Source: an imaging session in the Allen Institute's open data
# VIP cells keep following the screen after the mouse stops working

On the day of this recording, a mouse that had watched the same eight pictures flash in a steady rhythm for 43 sessions met something new: now and then a flash failed to come. For the first 18 minutes she tended to treat the picture after such a gap as a reason to lick. Then she gave up the task, and from there on a gap tended to make her sprint. The VIP interneurons of her visual cortex answered the gap with the same rising activity in both periods.

What did move these cells was the picture itself. VIP cells are best known as carriers of arousal, with weak visual tuning. Here each familiar picture held them at its own level of activity, in three visual areas at once. In this mouse, which ran most of the time, the picture explained more than twice as much of that level as running and pupil size together.

## The cells and the experiment

VIP cells are inhibitory neurons named for the vasoactive intestinal peptide they make. Other work has shown that they mainly inhibit somatostatin interneurons, which inhibit the dendrites of pyramidal cells and also inhibit the VIP cells in return. When VIP cells are active, pyramidal cells should therefore be more open to their inputs. Running and acetylcholine recruit VIP cells, and strong visual patterns often suppress them. Only VIP cells were recorded here, so every statement below about their partners is an inference.

The mouse, a female nearly six months old, was head-fixed on a running disc. A natural picture appeared for a quarter of a second, followed by half a second of grey, and repeated for typically nine seconds before another replaced it. Licking just after a change earned water. About 4% of flashes were left out, which stretched the grey interval to 1.25 seconds. The hour of the task had five minutes of plain grey on either side, and a short film ended the session.

A two-photon microscope followed the calcium indicator GCaMP6f about 11 times a second in 22 VIP cells. Four lay in primary visual cortex (V1), 271 µm deep. Thirteen lay in the lateral area LM, nine at 175 µm and four at 275 µm. Five lay in the anterolateral area AL, at 269 µm. Three further apparent cells were optical shadows of cells at the other depth and are not counted. Activity, with the glow of surrounding tissue taken away, is given as a percentage of each cell's baseline fluorescence. That baseline is mostly background, so percentages understate the true changes. "Inferred firing" is a rough estimate of spiking from those calcium signals.

## The ramp needs no experience of gaps

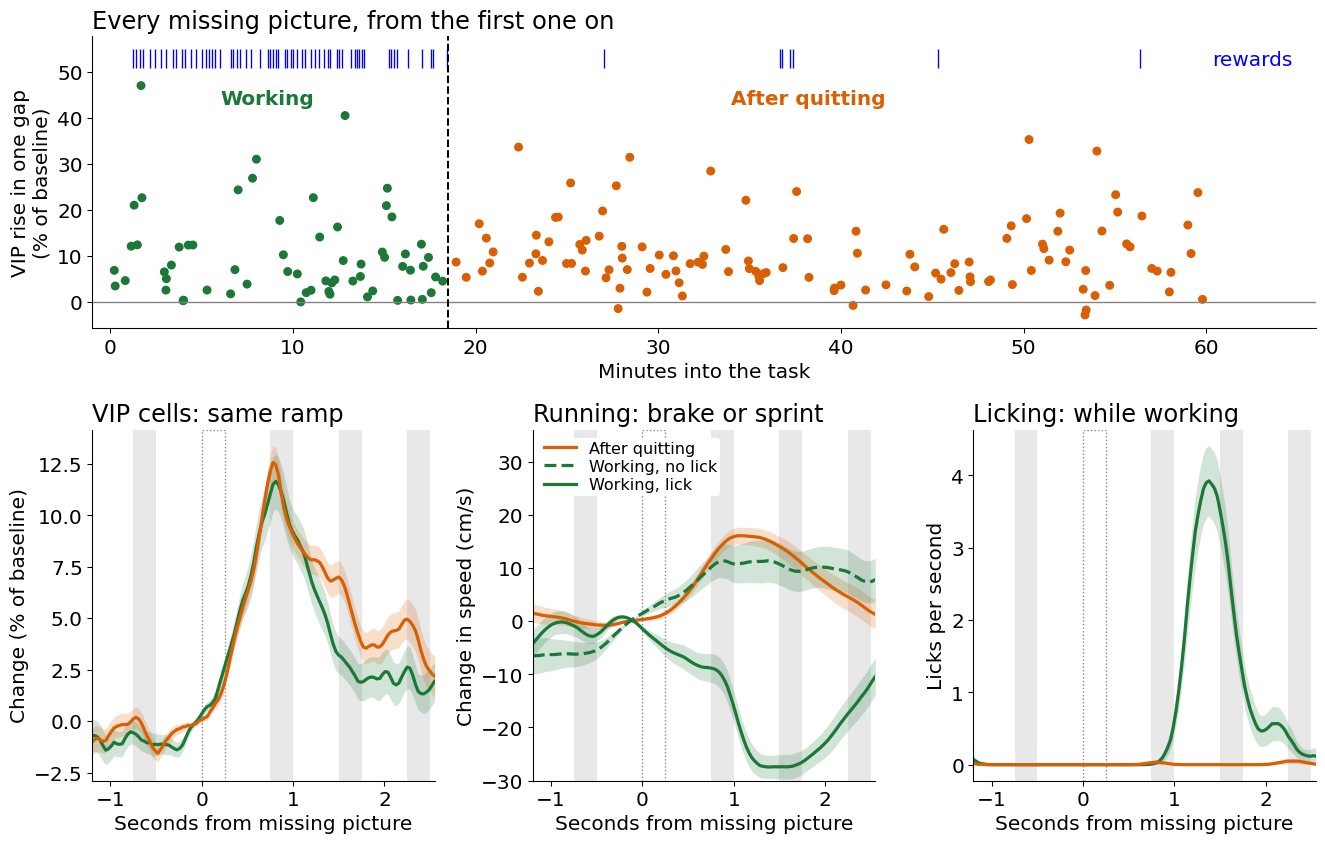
In the figure, each dot is one gap. Below, grey bars are pictures, the dotted box is the missing one, and shading around a curve is its standard error.

When a picture failed to appear, 19 of the 22 cells increased their activity and none decreased it. Across 184 gaps the population rose by 10.1%, against no net change over an ordinary flash. The median cell rose by 7% and the strongest by 51%. The ramp reached half height 0.48 seconds after the picture was due and peaked at 0.79 seconds, just as the next picture arrived and cut it off. On average the cells kept a similar schedule. Among the 16 clearest responders, half height came between 0.35 and 0.57 seconds, in no order that repeated from one set of gaps to another.

This ramp is a known feature of VIP cells viewing familiar pictures (Garrett and colleagues, 2020, PMC7043888). This session shows its first appearance. The very first gap produced a rise of 6.8%, larger than 95% of ordinary fluctuations, and the first five averaged 9.7%. Over the hour the ramp neither grew nor faded (rank correlation with time, 0.02). Whatever produces it was evidently in place from the start, and nearly two hundred repetitions did not wear it down as they might wear down a startle.

The ramp was largest in upper LM, at 16%, compared with 6% in deeper LM, 8% in AL and 4% in V1. With so few cells per site, of such unequal brightness, that ranking says little about the areas.

## The behaviour changed and the ramp did not

In the first 18.5 minutes the mouse caught 63 of 79 picture changes. Afterwards she caught 7 of 232. She had not become drowsy: her mean speed rose from 22 to 26 cm/s and her pupil was 8% wider.

While working, she almost never began licking during a gap (1 of 40 occasions). She licked at the picture that ended it on 26 of 48 occasions, or 54%, although it was the same picture as before. Ordinary repeats drew licks 6% of the time. Other mice make this error too, and a model in which synapses tire with repetition and recover during the gap reproduces it (Hu and colleagues, 2021, PMC8480767). A recovered response makes an old picture look new.

After she quit, only 1 of 119 returning pictures drew a lick. Gaps now made her accelerate by 15 cm/s on average, most of it before the picture came back, so she still noticed them. While working, she had slowed by 20 cm/s when she licked and gained 11 cm/s when she did not, often in a surge already under way. Whether the sprint came from quitting or from growing experience of gaps cannot be separated.

Through this switch, the VIP ramp measured 10.0% while she worked and 10.2% afterwards, equal to within about three percentage points. At equal pupil size, a fall of about five points remains possible. Largely the same cells carried it (correlation across cells, 0.88), although one V1 cell's ramp grew from 3% to 12%. The focus drifted in LM during the hour, but the 14 cells whose brightness held steady also kept their ramp (11% and 12%).

The size of a ramp was only a loose guide to what she did next. After quitting, it was unrelated to the size of the sprint (correlation 0.01). While she worked, larger ramps went with harder braking (correlation 0.38), and ramps followed by a lick were somewhat larger than the rest, 14% against 10%, a difference within chance. The likeliest reading is that the ramp arises on the sensory side of the decision, and circuits further on determine what the gap is used for.

## Each picture sets its own level of VIP activity

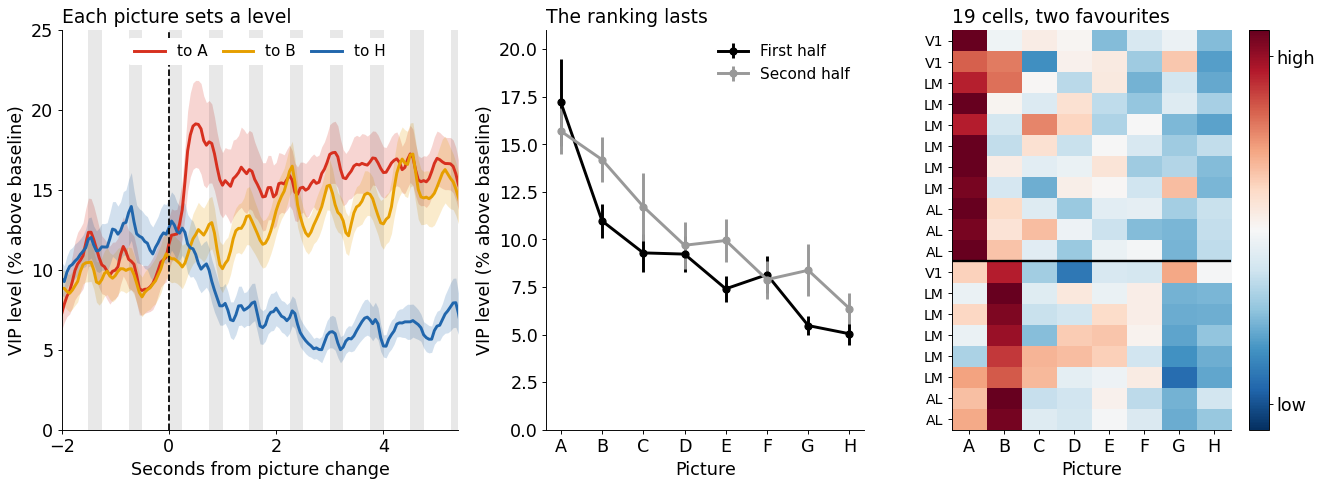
The pictures are lettered here from most to least effective. During repeats of picture A, the population sat 16.5% above baseline. During picture H it sat at 5.7%. That difference is about as large as the ramp, and it lasted as long as the picture kept repeating. The profile across the eight pictures was nearly the same in the two halves of the hour (correlation 0.90). It was shared between areas, closely between LM and AL (above 0.9) and more loosely with V1 (about 0.8).

Nineteen of the 22 cells distinguished the pictures more than shuffled labels would allow. A stricter count based on inferred firing, which misses weak activity, gave 11. Across the 316 runs of repeats, picture identity explained 28% of the variation in population activity. Running speed and pupil size together explained 6%, or 11% with a more flexible fit. The picture effect survived allowance for running, pupil, licking, gaze, brain movement and slow drift. The most selective cell, in V1, sat at 49% for its best picture and 4% for its worst.

The cells often held enough information to name the picture. From about a quarter of a second of activity during a grey interval, the current picture could be identified 42% of the time in held-out stretches of the session, where chance is 12.5%. Running, pupil and gaze managed only 15%. Accuracy was 41% while she worked and 43% after she quit. Lingering calcium contributes to this, and the sparser inferred firing gave only 18%. It is unlikely to be the whole story, because inferred firing late in the grey interval was itself four times higher after A or B than after H.

All 19 selective cells favoured one of just two pictures, 11 choosing A and 8 choosing B. Both kinds occurred in every area, although some cells liked both pictures and only 13 kept the same favourite in both halves. The two pictures worked differently. A change to A lifted the population by 7.6% within about half a second, and the cells favouring A fired most soon after each flash ended. The cells favouring B were nearly silenced by each flash of B, then rebounded late in the grey interval, and their level built up over about four flashes. Changes to the seven pictures other than A produced, on average, almost no immediate response (0.4%). These cells showed little sign of a general signal for change.

One plausible mechanism is that each picture strikes a different balance between excitation of VIP cells and their inhibition by somatostatin cells. With gratings, VIP cells in V1 prefer low contrast and somatostatin cells prefer high contrast (Millman and colleagues, 2020, PMC7591255). Pictures A and B may place weak contrast in the part of the visual field that these cells serve. That is a guess, since the pictures were not available for inspection. While working, the mouse detected changes to A and to H about equally well (8 of 10 and 9 of 10), so the level had no obvious effect on her performance.

## The gap looks like a release from suppression, with an overshoot

The flashing pictures, taken together, held VIP cells down. While the mouse ran, inferred firing was 2.4 times higher on the plain grey screen than during the task. Within the task it fell by about two thirds during each flash and recovered through the following grey. A gap let that recovery run on. The cells that gained most from minutes of plain grey were also those with the largest ramps (rank correlation 0.71, or 0.55 allowing for each cell's overall signal size).

The influence of the picture faded as the gap went on. Ramps were not detectably different after the eight pictures, and by late in the gap inferred firing was as high after H, which held the cells lowest, as after A. A circuit recovering from the last flash would behave this way. Electrical recordings in the same task likewise found that firing in visual cortex ramps straight through the moment of the missing picture (Nitzan and Buzsáki, 2025, PMC12094227).

One result goes against simple recovery. Late in a gap, inferred firing was about three times its level on steady grey, with the mouse running in both cases. Inferred firing exaggerates bursts, and the calcium rise itself suggests nearer twice. The cells seem to overshoot. A rebound from inhibition could do that, and so could an added input that signals expectation. Because the rhythm never varied, this session cannot decide between these.

The strength of the release was partly shared across visual cortex. From gap to gap, even two cells in one area barely varied together (average correlation 0.07). Pooled ramps in LM and AL did so modestly (0.38), while the four V1 cells showed no link to either. But the glow around the cells, which presumably pools the fibres of many VIP neurons, also ramped, and its ramps varied together across all three areas (about 0.6, even allowing for behaviour and picture). A common input could account for that.

## Arousal scales the ramp, and reward adds nothing visible

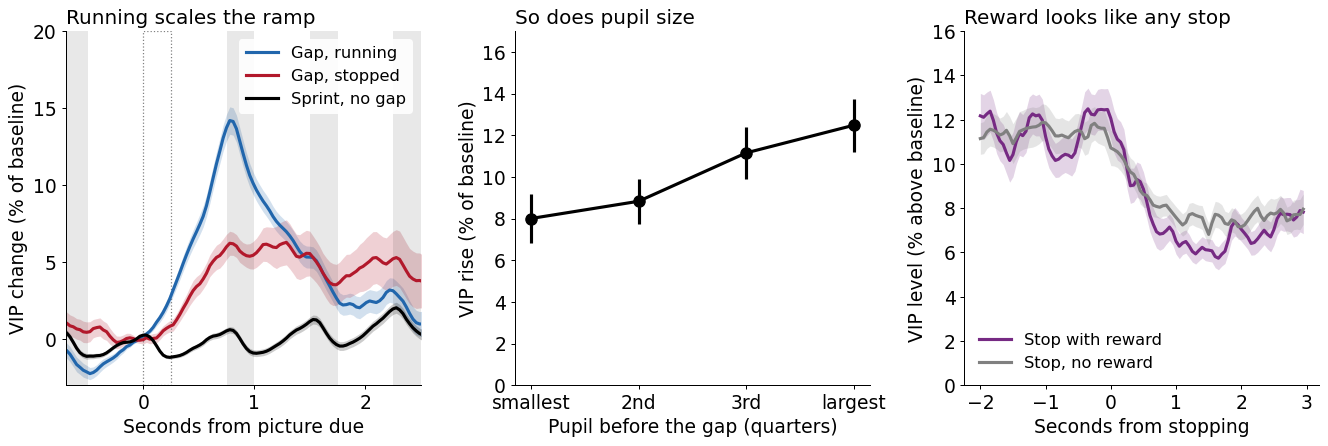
The mouse ran in surges, peaking about every six seconds, so gaps caught her in many states. The ramp was 11.9% when she was running and 5.4% when she had stopped. It grew from 8.0% with the smallest quarter of pupil sizes to 12.5% with the largest. Pupil size still mattered once speed and time in the session were allowed for (correlation 0.29).

Movement did not create the ramp, however. On 18 gaps during which she stayed still throughout, the cells rose by 4.1%. When she was running but did not speed up, they rose by 12.2%. Spontaneous accelerations during ordinary flashes, averaging 23 cm/s and so larger than those that gaps provoked, raised VIP activity by only 0.1% over the same interval. The ramp was also intact on gaps without a rapid eye movement, and unrelated to sideways movement of the brain.

This fits a circuit in which arousal, perhaps through acetylcholine, supplies a standing drive, and the pictures determine how much of it is expressed. It may also explain why quitting made so little difference: this mouse lost interest in the task without losing her arousal.

Water did not excite the population. Around the 70 earned rewards, for which she braked and drank, activity fell by 4.3%. Around 109 stops with no licking or reward it fell by 3.7%, with a similar pattern across cells (correlation 0.78). Reward activates most VIP cells across the cortex of mice first learning an auditory task (Szadai and colleagues, 2022, PMC9683790). Its absence here may reflect how predictable the water had become, or a small response may be hidden under the effect of stopping.

## Long pauses quieten nine cells and turn three on

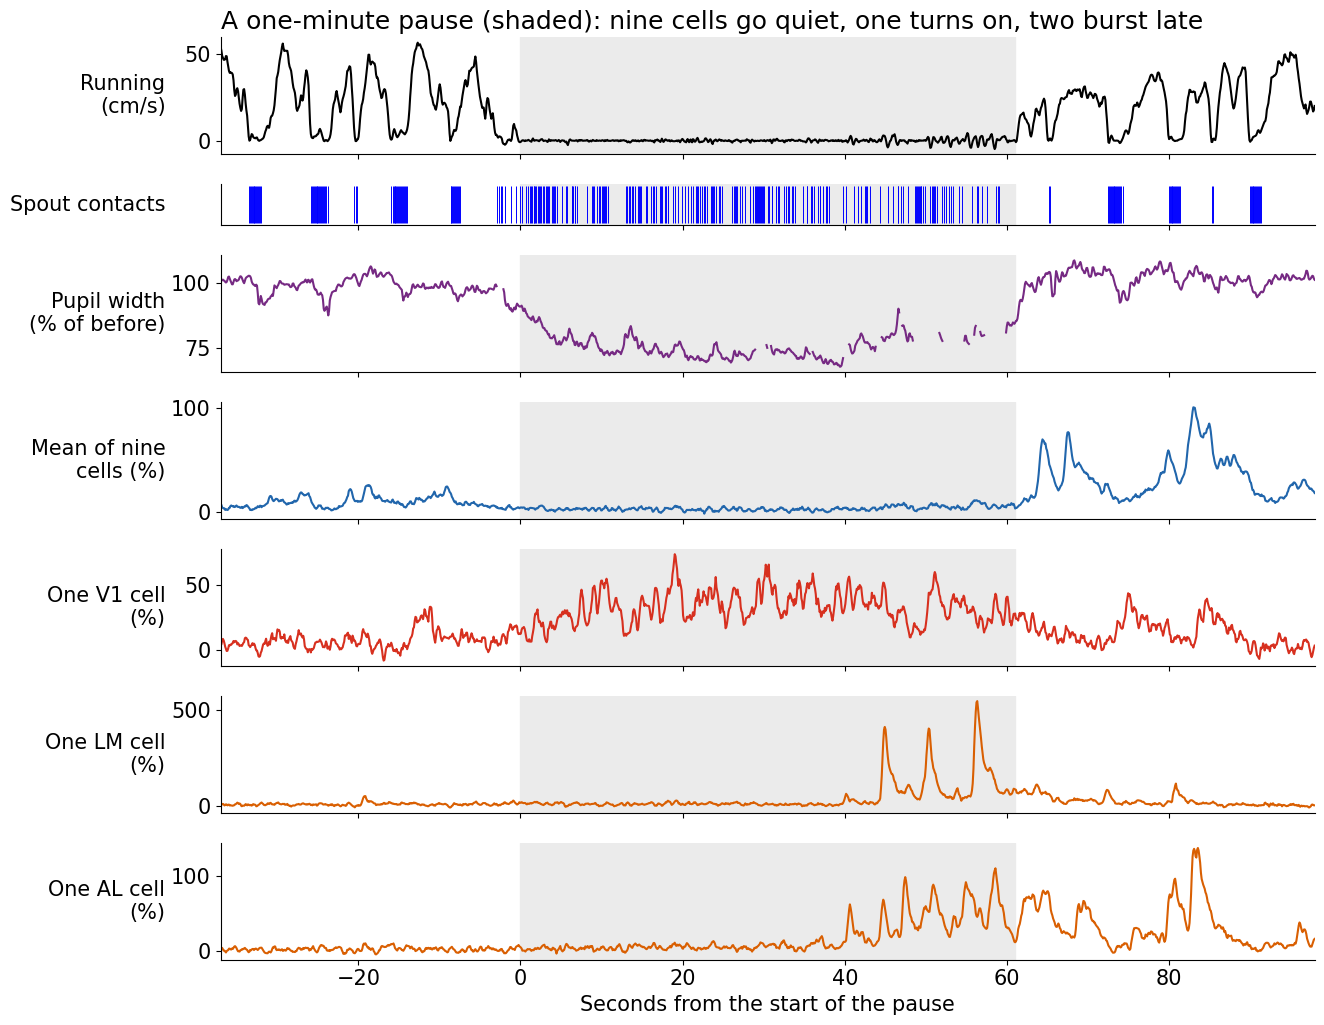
Six times during the task the mouse stopped for more than eight seconds. In the longest pause, shown here, her pupil narrowed by a quarter. Five of the six included irregular contacts with the spout, so she may have been grooming rather than resting. Across the six pauses, nine cells went nearly silent, falling from an average of 16% during running to 3%. That is the expected behaviour of VIP cells.

Three cells, one in each area and all about 270 µm deep, did the reverse. A V1 cell rose from 7% to 33%. It did so in five of the six pauses, including the one without spout contacts, and stayed active for up to a minute. Two of its neighbours fell silent at the same time, and the surrounding tissue brightened only slightly, so a general optical change is an unlikely cause. It ignored brief stops, and outside the longest pause its activity was unrelated to pupil size (correlation −0.03). It seems to mark long pauses rather than low arousal generally.

The other two, in LM and AL, rose from 11% to 43% and from 6% to 25%. They fired in large separate bursts when the camera lost sight of the pupil, perhaps because the eye was shut or covered. With the eye in view they were no more active than during running, so they may have been responding to grooming or to the interrupted view. The V1 cell was equally active with the eye open.

At least one molecular subtype of VIP cells is known to be less active during running (Bugeon and colleagues, 2022, PMC9279161). That subtype is thought to lie in layer 1, well above these cells, whose identity is unknown. The evidence here amounts to under two minutes of pauses, but it shows that the VIP population does not switch off as a whole.

## A surge of activity around the start of the film

After the closing grey period, a 30-second film played ten times. During the first two showings, VIP activity while the mouse ran averaged 46%, about twice the peak level reached in a gap. She then stopped for nearly a minute. Over the last six showings activity averaged 14%, at almost the same running speed, and 20 of the 22 cells had declined.

New pictures are known to drive VIP cells while familiar ones suppress them (Garrett and colleagues, 2020), and the film may have prolonged the surge in that way. But it did not start it. Activity was already 33% in the preceding half minute, and about 65% in the last two seconds of plain grey. This single episode cannot separate a fading response to the film from a passing change in the mouse's state.

## What this suggests about the circuit

In this one mouse, most VIP cells behaved as though three things set their output. The current picture fixed a level, the time since the last flash allowed a climb from that level, and arousal scaled the climb. Whether the animal was working for water mattered little. If these cells disinhibit pyramidal neurons as they do in other experiments, then even thoroughly familiar scenes each leave the cortex under a different degree of inhibition, and that inhibition loosens within about half a second when an expected picture fails to come.

